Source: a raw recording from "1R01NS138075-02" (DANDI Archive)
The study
The authors ask which neural circuits underlie self-directed behaviour during mirror exposure, and how neurons of the anterior cingulate cortex (ACC) respond to a mirror. They image ACC neurons with a head-mounted one-photon miniscope (Inscopix nVista) in mice free to move in an open box with a mirror on one wall, while a separate camera records behaviour.

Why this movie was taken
It is one of several similar 45 min recordings from different mice, made to collect ACC activity alongside behaviour. This adult male C57BL/6J mouse expresses GCaMP6f, which brightens as calcium rises in active neurons. Left: fluorescence. Right: the same field, each pixel minus its 25th percentile in this clip. The excerpt begins 30.2 min into the recording and runs 0 to 59.65 s: 200 frames about 0.3 s apart, each the average of 6 raw frames taken at about 20 Hz, so fast events are blurred. Contrast is fixed. The stored movie appears downsampled and background-filtered; dark halos round bright cells are likely artefacts. Motion and bleaching were not corrected for this clip. Scale is uncertain and orientation may be changed. Behaviour and times of mirror approach are not shown, and the clip was not chosen for its content.

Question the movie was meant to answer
How does the activity of ACC neurons vary over time in a mouse free to move near a mirror?

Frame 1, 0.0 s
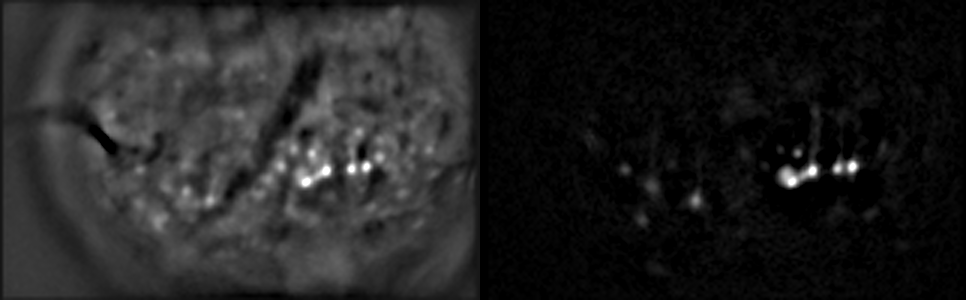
The tissue is the mouse anterior cingulate cortex, a frontal midline area whose excitatory and inhibitory neurons are known from other work to help monitor actions, evaluate outcomes and direct attention. When one of these neurons fires, calcium enters through voltage-gated channels and binds GCaMP6f, which brightens within about a tenth of a second and fades over several tenths of a second or longer as calcium is cleared. The recording therefore tests which cells fire, when, and whether they fire together while the mouse moves freely near a mirror.

Activity is already under way and sparse. A row of four or five neurons on one side of a blood vessel, the dark oblique streak where haemoglobin absorbs light, stands well above its own low level for this minute, while a few scattered cells across the vessel are weakly raised and most of the field is near baseline. Thin, roughly parallel processes run from two of the active cells toward the same side. They are probably apical dendrites of pyramidal neurons filled with calcium, which would mean the cortex is seen partly side-on, with the somata in a layer. Overlapping out-of-focus light means the broad glow beside the brightest cell could be a deeper neighbour. Whether the row shares input cannot be judged from one frame.

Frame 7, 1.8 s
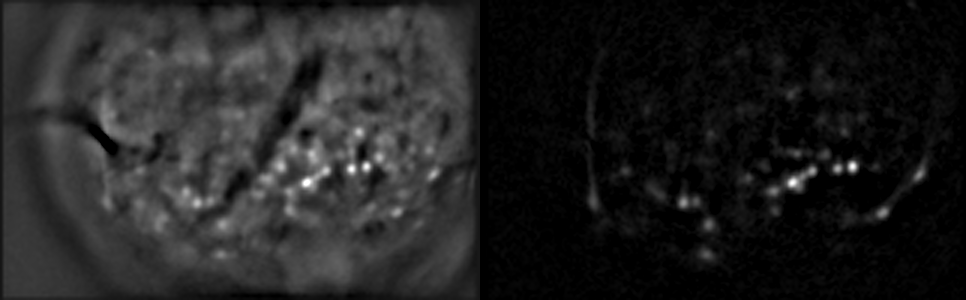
Activity is passing from the strongly active row to a wider, weaker set of neurons. The broad glow beside the brightest cell fades within about 0.9 s while the compact soma stays bright, which supports the idea that it was a separate, probably deeper, neuron. Its calcium is being cleared after firing stopped or slowed. The remaining row cells dim more gradually and unequally, and the outer cell of the pair farthest from the vessel stays brightest, so it probably keeps firing at a reduced rate.

Across the vessel, a second neuron brightens beside one already raised at about 0.6 s. A faint process above it, parallel to the earlier ones, shows briefly around 0.9 to 1.2 s, strengthening the apical-dendrite reading. Several dim cells near the row and below that pair follow, a staggered recruitment rather than one synchronous burst.

From about 0.9 s, compact spots and curved lines also brighten along both margins. The tissue there holds its position to within about a tenth of a soma's width, too little to make signals this strong, so these are probably neurons with their processes, perhaps bent in the image by the edge of the lens.

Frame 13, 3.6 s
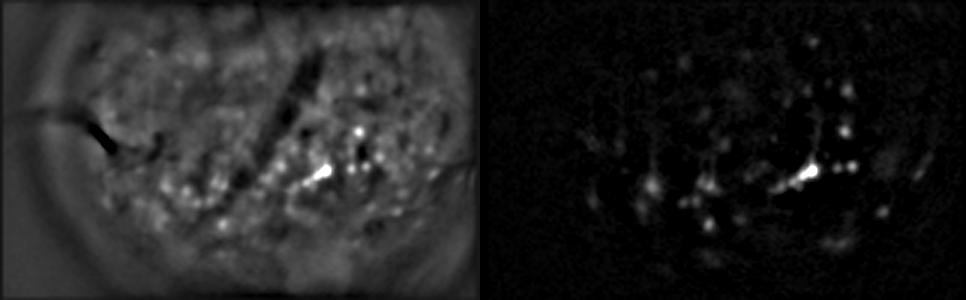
One neuron in the row now fires a strong burst while its neighbours quieten. The cell at the row's end nearest the still-active pair starts climbing at about 2.7 s and keeps brightening to 3.6 s. That is longer than a single-spike GCaMP6f rise, so it probably reflects repeated spikes stacking calcium. A process tapering out of this soma brightens with it, the clearest support yet for an apical dendrite invaded by calcium. The formerly brightest cell and the distant pair dim over the same period, so the row is not firing as one unit. The brightness bridging the leading cells could be a second active neuron or overlapping light.

Recruitment elsewhere stays staggered: one cell across the vessel peaks near 2.7 to 3.0 s and then declines, two groups there brighten beneath parallel processes, and cells above the pair come on from about 3.0 s. The margin spots peak near 1.8 to 2.1 s and lose about half their signal by 3.6 s, while their curved processes fade sooner. That is how calcium clears from a soma and its thinner dendrite, which supports firing there.

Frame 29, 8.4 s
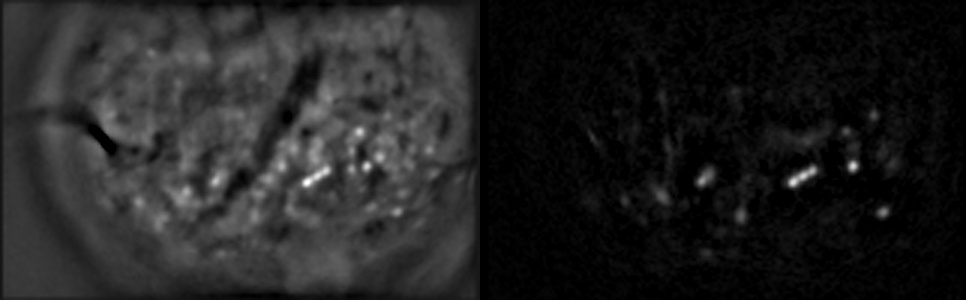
Firing passes along the row and restarts in neurons that had quietened. The end cell decays slowly from its burst, and its process fades well before its soma, probably because thin dendrites clear calcium faster or because their weaker signal sinks into background first. By 6.0 s the row's original leader, which had dimmed to about a third, has fired again, with brief glow on both sides of its soma that could be its dendrites or a deeper cell. By 6.9 s the cell between them has lit, and all three then dim slowly together. These resolved somata favour a separate active neuron as the source of the earlier bridging light. Their order could reflect shared input or chance.

Across the vessel, one neuron peaks near 6.9 s with a long, straight process tapering from its soma, strong further support for a pyramidal apical dendrite. As it decays, an adjoining cell brightens by 7.5 s.

One of the margin neurons active near 2 s bursts again from 6.0 to 6.6 s, more strongly and with its curved process lit. Its return at the same site makes neuronal firing much likelier than tissue movement. The outer cell of the distant pair also fires anew near 7.8 s, so neurons re-enter one by one.

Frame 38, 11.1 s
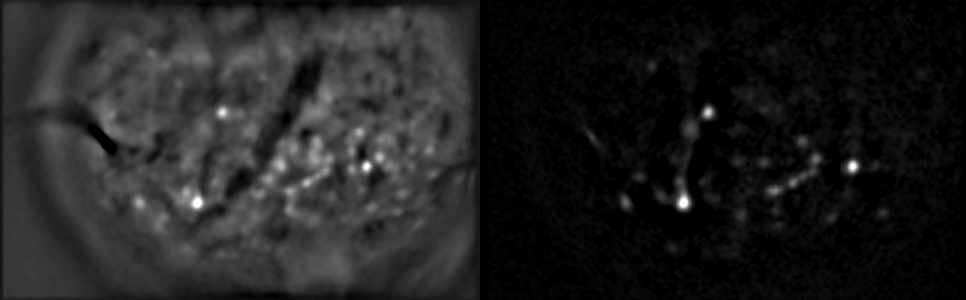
Activity is shifting back across the vessel, where a neuron fires the strongest burst on that side so far. Its soma appears at about 9.6 s and climbs to 11.1 s, too long for one spike, so repeated spikes are probably stacking calcium. A broad, soft spot lies along the line of its process, and a faint trunk beyond the spot forks far from the soma at 9.6 to 10.2 s, as an apical dendrite does where its tuft begins. The spot is already visible at 9.3 s and peaks with the fork at 9.6 to 9.9 s, then dims while the soma is still rising; the stretch of process joining it to that soma is clear only from about 10.2 s. Calcium entering the far dendrite before the soma had charged could explain this order. So could an overlapping neuron that fired slightly earlier, because at 9.6 s a process also runs from the spot toward a different, weakly active soma. A compact neighbour beside the spot brightens from about 9.6 s.

Nearby, another neuron and its long, straight process light together by 9.0 s. The process is gone by about 10.2 s while the soma persists, repeating the faster dendritic decay seen earlier.

The three row cells keep dimming as a neighbour at the vessel end joins at 10.2 s. The outer cell of the distant pair fires again, strongest by 11.1 s. Recruitment remains staggered, and no link to behaviour can be drawn.

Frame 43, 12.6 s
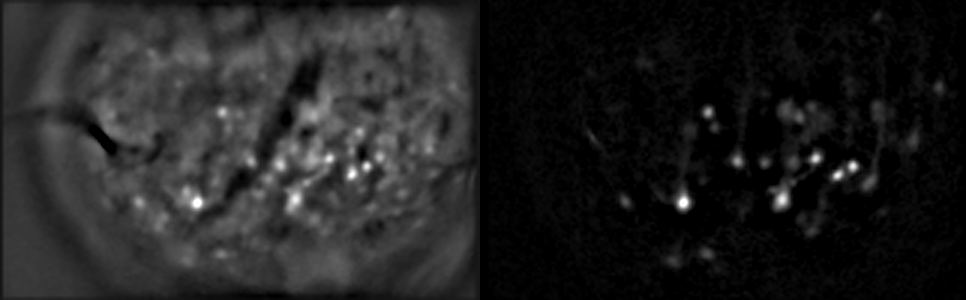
Recruitment now broadens across the row side of the vessel, with at least five neurons rising within about 1.2 s. A neuron at the vessel's edge comes first, at 11.4 s, with a long, straight process that is brightest near 11.7 to 12.0 s and fades before its soma, the same apical-dendrite pattern as earlier. A neuron just beyond the row's far end lights at about the same time, while the row's own cells keep dimming.

A neuron beside the row's vessel end then climbs steadily from 11.4 to 12.6 s, probably through repeated spikes. The strong outer cell of the distant pair gains an active neighbour at 11.7 s, which overtakes it as it dims slightly. Farther out, another soma and its process light from 12.0 s, and soft, broad patches appear at 12.3 s, probably deeper, out-of-focus cells.

The resolved somata hold position, so tissue movement is an unlikely cause. Shared excitatory input could explain the clustering, but onsets remain staggered. Across the vessel, the bursting soma stays bright while its process weakens.

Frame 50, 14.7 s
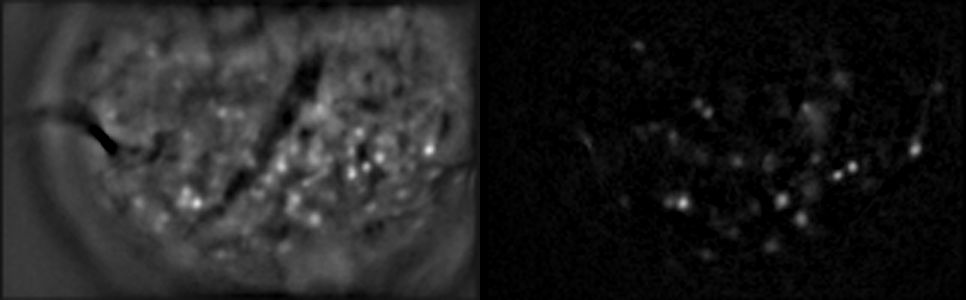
The broad recruitment is subsiding: most row-side neurons dim together from about 13.2 s, as calcium is cleared faster than new spikes bring it in. The straight processes and soft patches sink into background by 13.8 s while the compact somata persist, as in earlier decays. The large neuron that climbed until 12.6 s holds near its peak to about 12.9 s, then fades. A thin, beaded line running obliquely from it fades by 13.8 s; it lies along the row of dimming somata, so the beads are probably those cells, although a dendrite could cross them. The bright pair beyond the row dims more slowly, perhaps sustained by some continued firing.

New firing is local and staggered. A neuron next to the large one rises from 12.9 s to about 13.8 to 14.1 s, with a brief process of its own. Across the vessel, a neighbour of the dimming burst cell lights by 13.8 s. Near the far margin, a compact soma brightens by 14.4 to 14.7 s with a faint process, which favours firing over tissue shift. A diffuse patch at 14.7 s may be deeper activity.

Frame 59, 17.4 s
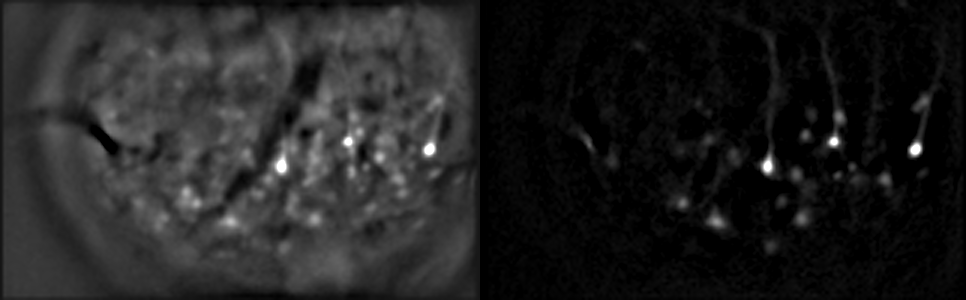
Three separated pyramidal neurons now carry the strongest activity, after a lull in which most earlier cells cleared their calcium. The far-margin neuron climbs first, to a high level by 15.6 s, and stays bright to 17.4 s, so it probably keeps spiking. Its process meets a second spot, which could be a branch point or another cell.

Two neurons, one beside the vessel and one between it and the margin, first stand out together at 16.8 s and become intense by 17.4 s, probably through bursts of spikes. Their long apical dendrites light with them, parallel to the marginal cell's; the vessel-side dendrite bends far from its soma, perhaps toward its tuft. Back-propagating spikes or dendritic calcium entry could both contribute. Their near-matching onsets could reflect shared input, but one coincidence cannot exclude chance.

The earlier diffuse patch sharpens into a wedge at 15.0 s, then fades, consistent with a brief neuronal event partly out of focus. Near the vessel's lower end, a triangular soma rises more slowly from about 15.6 s.

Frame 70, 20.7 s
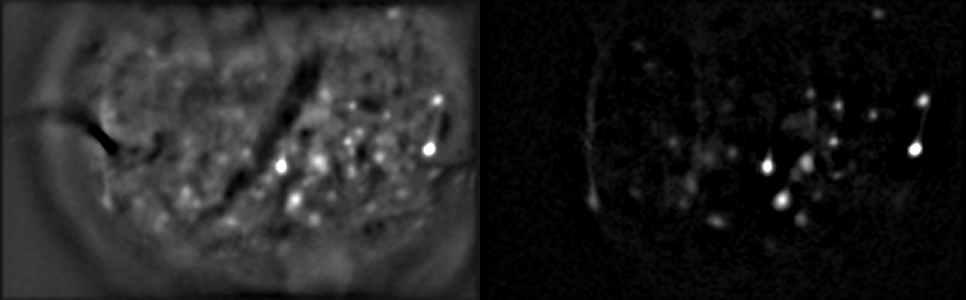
Firing passes from the three leading neurons to cells around the vessel-side one, while the leaders clear calcium at different rates. All three apical dendrites are still lit at 18.0 s. The middle neuron then dims most, whereas the vessel-side soma stays intense as its dendrite fades, leaving only a short proximal stump by 20.7 s. Slower calcium clearance from the larger soma, or some continued spiking, could explain this.

A neighbour of the vessel-side cell peaks at about 18.0 to 18.6 s and decays. A second neuron nearby climbs from about 19.5 s to become strong by 20.7 s, when a third also brightens, so recruitment remains staggered.

The spot on the marginal neuron's process becomes compact and bright by 20.1 s while the rest of the process stays dim, favouring a separate overlapping cell over a branch point.

At the opposite margin, a long process with a soma-like base appears from 20.4 s. The same site lit near 1.8 s, and the tissue around it holds still, so it is probably a pyramidal neuron at the edge of the lens firing again.

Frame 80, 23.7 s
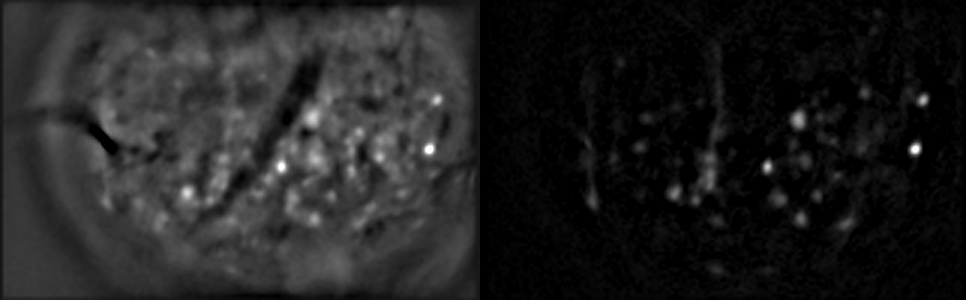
Firing keeps passing between neighbouring neurons while the earlier leaders wind down. The strong cell beneath the vessel-side neuron clears calcium from about 21.3 s, just as an adjacent cell lights with a short proximal process, peaks near 21.6 s and decays. The third neighbour rises more slowly, stays up to about 22.2 s, then dims. The vessel-side and marginal somata fade only gradually, about 6 s after becoming intense. That is long for GCaMP6f decay alone, so both probably kept firing at a falling rate. As the marginal process disappears, its second spot persists, again favouring a separate cell.

New activity then appears on both sides of the vessel. A neuron farther up beside it is faint at 23.1 s but bright by 23.7 s, probably a fresh burst. Across the vessel, a soma active from 21.3 s gives way to an elongated cluster beneath a long process, probably overlapping pyramidal neurons and an apical dendrite.

At the opposite margin, the process fades before its base, and the base loses about half its signal over 3 s. Both fit a pyramidal neuron clearing calcium.

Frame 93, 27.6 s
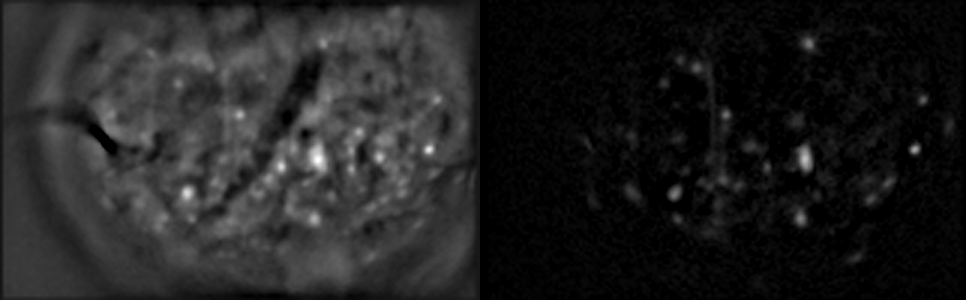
Firing moves through neighbouring neurons across the vessel, then starts afresh on the row side. The elongated cluster resolves into two adjacent compact somata by 24.3 s, supporting overlapping neurons. The long process is strong as they peak, so it is probably an apical dendrite of at least one of them. A larger neighbour climbs to a peak near 24.9 s with a faint parallel process, rises slightly again at 25.8 s as if it fired once more, then loses more than half its signal by 27.6 s, outlasting the process.

Farther along, a soft patch beside the dendrite gives way by 25.8 s to a compact spot and an elongated body. The body fades first, favouring two sources over one cell. At 27.6 s a long process reappears beside the remaining spot, above only weakly active cells; its soma may be dim or out of focus.

On the row side, one neuron peaks around 24.3 to 24.9 s and another near 25.8 s, while the earlier vessel-side and marginal cells keep clearing calcium. An elongated source then becomes intense between 27.0 and 27.6 s, probably through a rapid burst in one neuron or two overlapping ones. A soma-like spot near the vessel's upper end appears alongside it.

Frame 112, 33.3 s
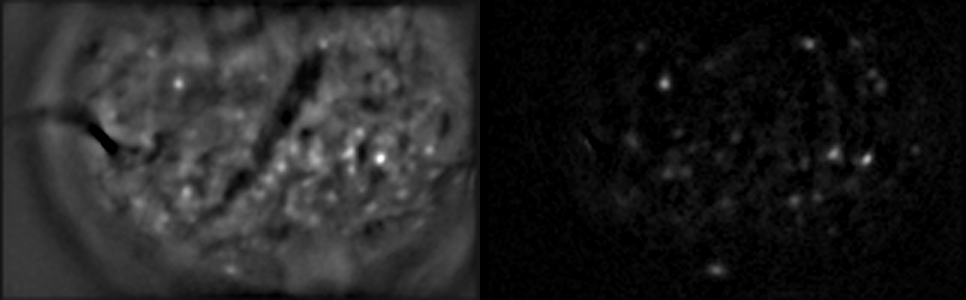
Activity condenses into a brief local cluster, falls to a lull, then restarts elsewhere on the row side. The elongated source peaks near 28.2 s and clears over about 3 to 4 s. It shrinks largely as one body, favouring a single bursting neuron; a dim lobe from 29.7 s and the spot beside it at 31.5 s are probably neighbours. Three compact neurons just beyond it stand out together by 29.4 s, though the middle one was already weakly raised. Two fade by 30.6 s while the third lasts past 31.5 s, so shared input is possible, but their calcium histories differ. Activity across the field is among its lowest of the minute at 31.5 to 32.4 s.

The neuron at the vessel's upper end and one across the vessel are both strong at 28.5 s, weaker by 30.6 to 31.5 s, and stronger again at 32.4 s. Both probably fired anew, perhaps with common drive, though two coincidences cannot exclude chance. The long process across the vessel has gone by 28.5 s.

By 33.3 s two row-side somata toward the margin lead, the inner one with a thin, oblique process from 32.7 s. A compact spot near the lower margin also brightens, reaching its peak by 33.6 s at a place that lit near 21.9 s, so it is probably a neuron.

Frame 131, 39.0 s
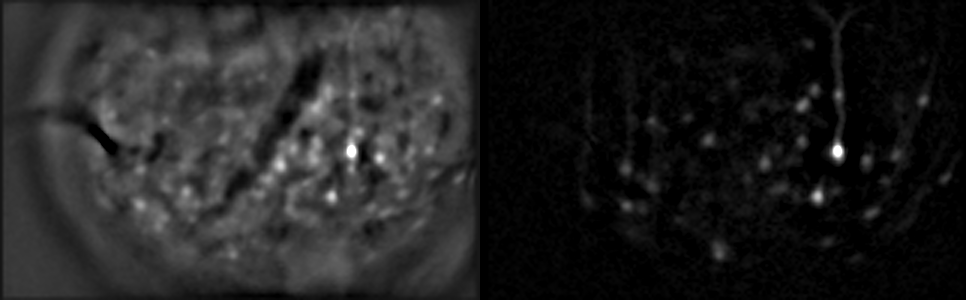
One pyramidal neuron fires the strongest burst of this interval, filling its apical dendrite with calcium. Its trunk is faint at 37.8 s; by 38.1 s the soma is bright and the trunk already forks far from the cell body, and both are intense by 39.0 s. The fork probably marks the start of the apical tuft, so the parallel dendrites probably point toward the pia, strongly supporting the side-on reading. Back-propagating spikes, dendritic calcium spikes or both could carry calcium that far. A spot along the trunk, clear from 38.4 s, could be a branch point or an overlapping cell.

The burst arises within a cluster that was already active. One leading soma lights with its obliquely running process again at 34.2 s, then resolves into two touching cells by 35.1 s. The later straight trunk follows a different path, so it probably belongs to another neuron there.

A vessel-side neuron fires briefly near 34.8 to 35.1 s and dims by 36.0 s. Across the vessel, two long processes light near 34.2 to 34.5 s, one rising from a soma, and several somata rise around 37.2 to 38.1 s beneath further processes. By 39.0 s another row-side neuron joins. At the far margin, a compact spot with a short, curved process peaks near 37.5 s and fades over about 1 to 2 s, as a neuron would.

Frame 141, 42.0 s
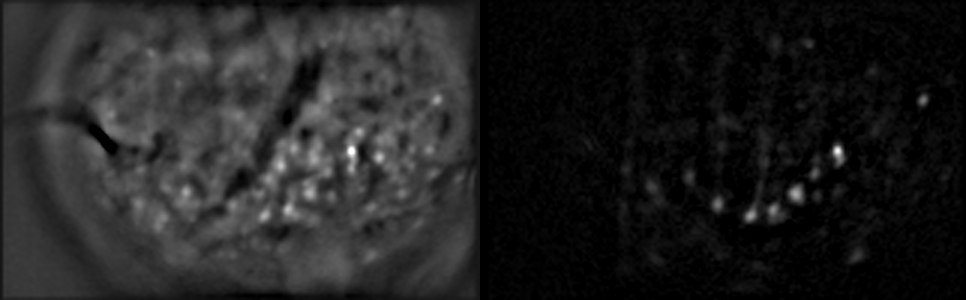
Firing passes from the bursting pyramidal neuron to a row of neighbours reaching the vessel's lower end. The burst cell's fork fades first, its trunk is nearly gone by 40.5 s, and its soma remains strong but dimming at 42.0 s, repeating the faster dendritic decay. The spot on the trunk follows it within about 0.3 s, which favours a swelling or branch point without excluding a separate cell. A lobe persists beneath the soma, perhaps a basal dendrite or a touching neuron. Near the far margin, a compact neuron fires on its own, peaking at about 40.2 s.

Several somata toward the vessel rise weakly from 39.6 to 40.5 s. A large, triangular neuron then becomes strong by 41.1 s, together with the next cell along; as these dim, two cells still nearer the vessel's end stand out at 42.0 s, one with a long, probably apical, dendrite. This stepwise order could reflect shared or local excitatory input, but one sequence cannot exclude chance.

Faint parallel processes also appear by 42.0 s at the vessel and across it, probably dendrites of dim or out-of-focus neurons, although most somata across the vessel have quietened.

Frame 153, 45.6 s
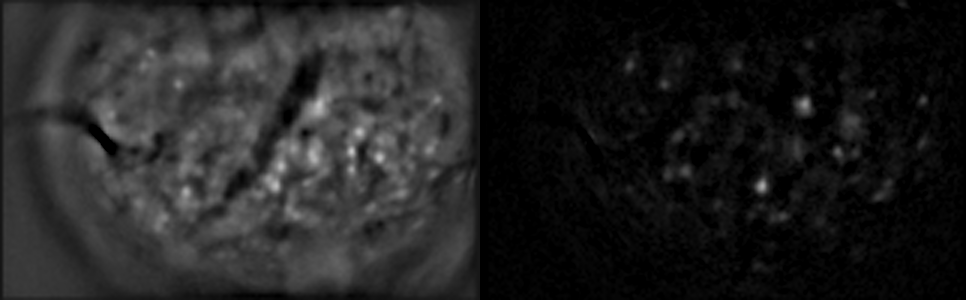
Activity falls to a lull as the row clears calcium, then restarts in two separate neurons. The row somata dim from 42.6 s while the earlier burst cell decays slowly, still visible at 45.6 s. Its lobe outlasts the apical trunk by several seconds, which slightly favours a touching neuron over a thin basal dendrite. Two neighbours fire weakly in the meantime, one near 42.6 s and one near 43.8 s.

The neuron at the row's vessel end, nearly dark at 43.8 s, re-brightens by 44.4 s with faint light along its former dendrite, so it probably fired again. By 45.0 s a neuron farther up beside the vessel and another just above the row light together. Both peak at 45.3 s and are already dimming at 45.6 s, perhaps under shared drive. Only the one above the row shows a clear apical dendrite: its long, straight trunk is strongest at 45.3 s and lost by 45.6 s, while the soma persists.

A broad soft patch nearby is probably a deeper neuron. Across the vessel, scattered compact somata rise weakly from 45.0 s. The field barely moves, so sparse, low-rate firing is likelier there than tissue shift.

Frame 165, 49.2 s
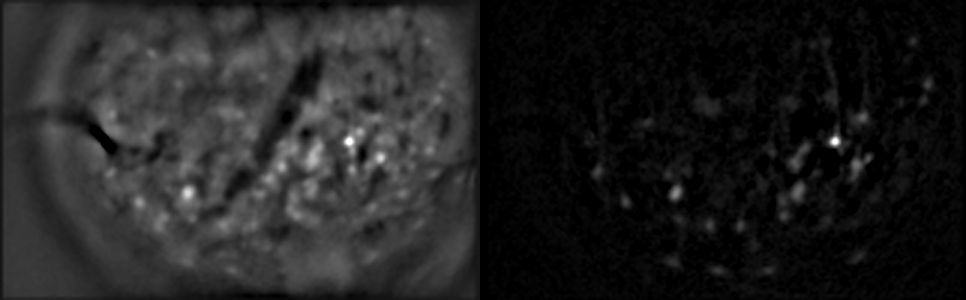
Firing moves from the vessel-side neurons to their row-side neighbours, ending in a fresh pyramidal burst. The neuron just above the row clears most of its calcium by 46.8 s, while the one farther up beside the vessel dims until about 48 s. Two touching somata reach a moderate level by 46.8 to 47.1 s and stay active for almost 2 s, so they probably share input or keep spiking. Another neuron peaks around 47.4 to 47.7 s, as does a compact soma nearer the margin, where parallel, probably apical, dendrites light briefly.

A different neuron then appears by 48.6 s with a faint apical dendrite; both intensify by 49.2 s, consistent with repeated spikes and calcium entry along the trunk. Several neighbours brighten alongside it, perhaps under shared excitation.

Across the vessel, one neuron peaks near 46.8 to 47.4 s and decays; another is strong by 49.2 s. A broad patch at 48.6 s is probably deeper activity.

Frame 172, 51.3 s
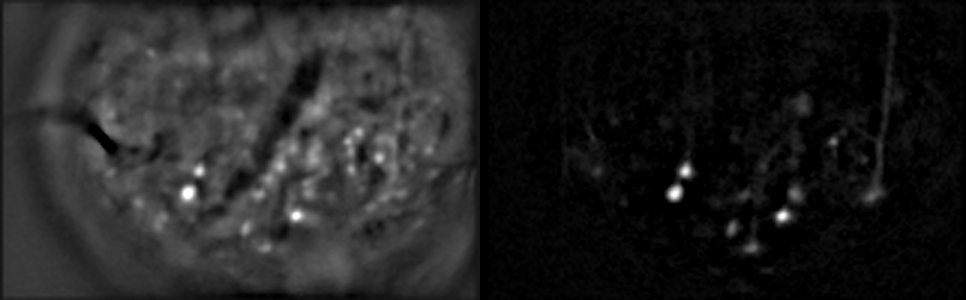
Firing passes from the row-side burst to separate neurons on both sides of the vessel. The burst cell's apical dendrite fades by 50.4 s while its soma clears calcium more slowly, and most of its neighbours dim.

Across the vessel, the neuron strong at 49.2 s dips near 50.4 s as an adjacent soma appears. Both then become intense by 51.3 s, so the first probably fired anew, perhaps with shared drive. Farther out, another neuron and its process peak near 49.5 to 49.8 s and decay.

On the row side, a weakly active cell climbs from 49.8 s, probably through repeated spikes, while its touching neighbour decays only partly. A triangular soma with a short apical process follows by 50.4 s, and a compact neighbour by 51.0 s.

Toward the margin, a long apical dendrite lights by 50.4 s and is strong by 50.7 s, while its broad soma stays modest. That soma may be out of focus, or dendritic calcium entry may be strong; 0.3 s frames cannot show where the signal began.

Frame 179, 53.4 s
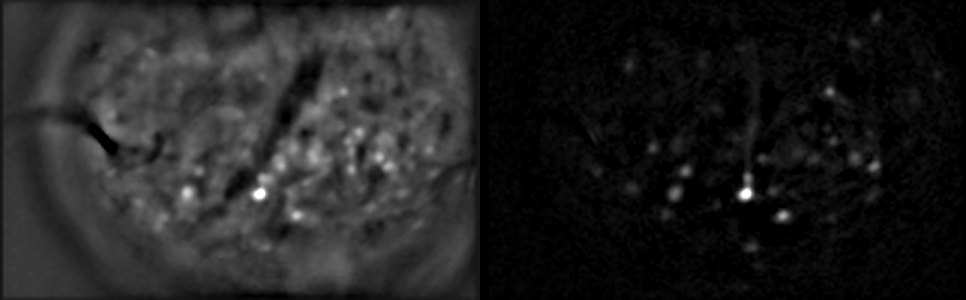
Activity narrows onto one pyramidal neuron beside the vessel's lower end while the cells that led at 51.3 s clear their calcium. Its soma is faint at 51.6 s and climbs for almost 2 s to become intense by 53.4 s, so repeated spikes are probably stacking calcium. A faint apical dendrite shows by 52.2 s and strengthens as the soma climbs, consistent with continued back-propagating spikes, dendritic calcium entry or both. A compact spot just above the soma stands out only from 53.1 s, so it could be a touching neuron or a swollen proximal dendrite.

The two bursting neurons across the vessel dim together without a second rise. The long dendrite toward the margin is gone by about 52.2 s while its soma lingers, and the strong row-side neuron decays more slowly than its touching neighbour.

Many scattered weak spots, mostly compact, appear on both sides from 52.8 s. The tissue holds still at this time, so they are probably broad, low-rate recruitment.

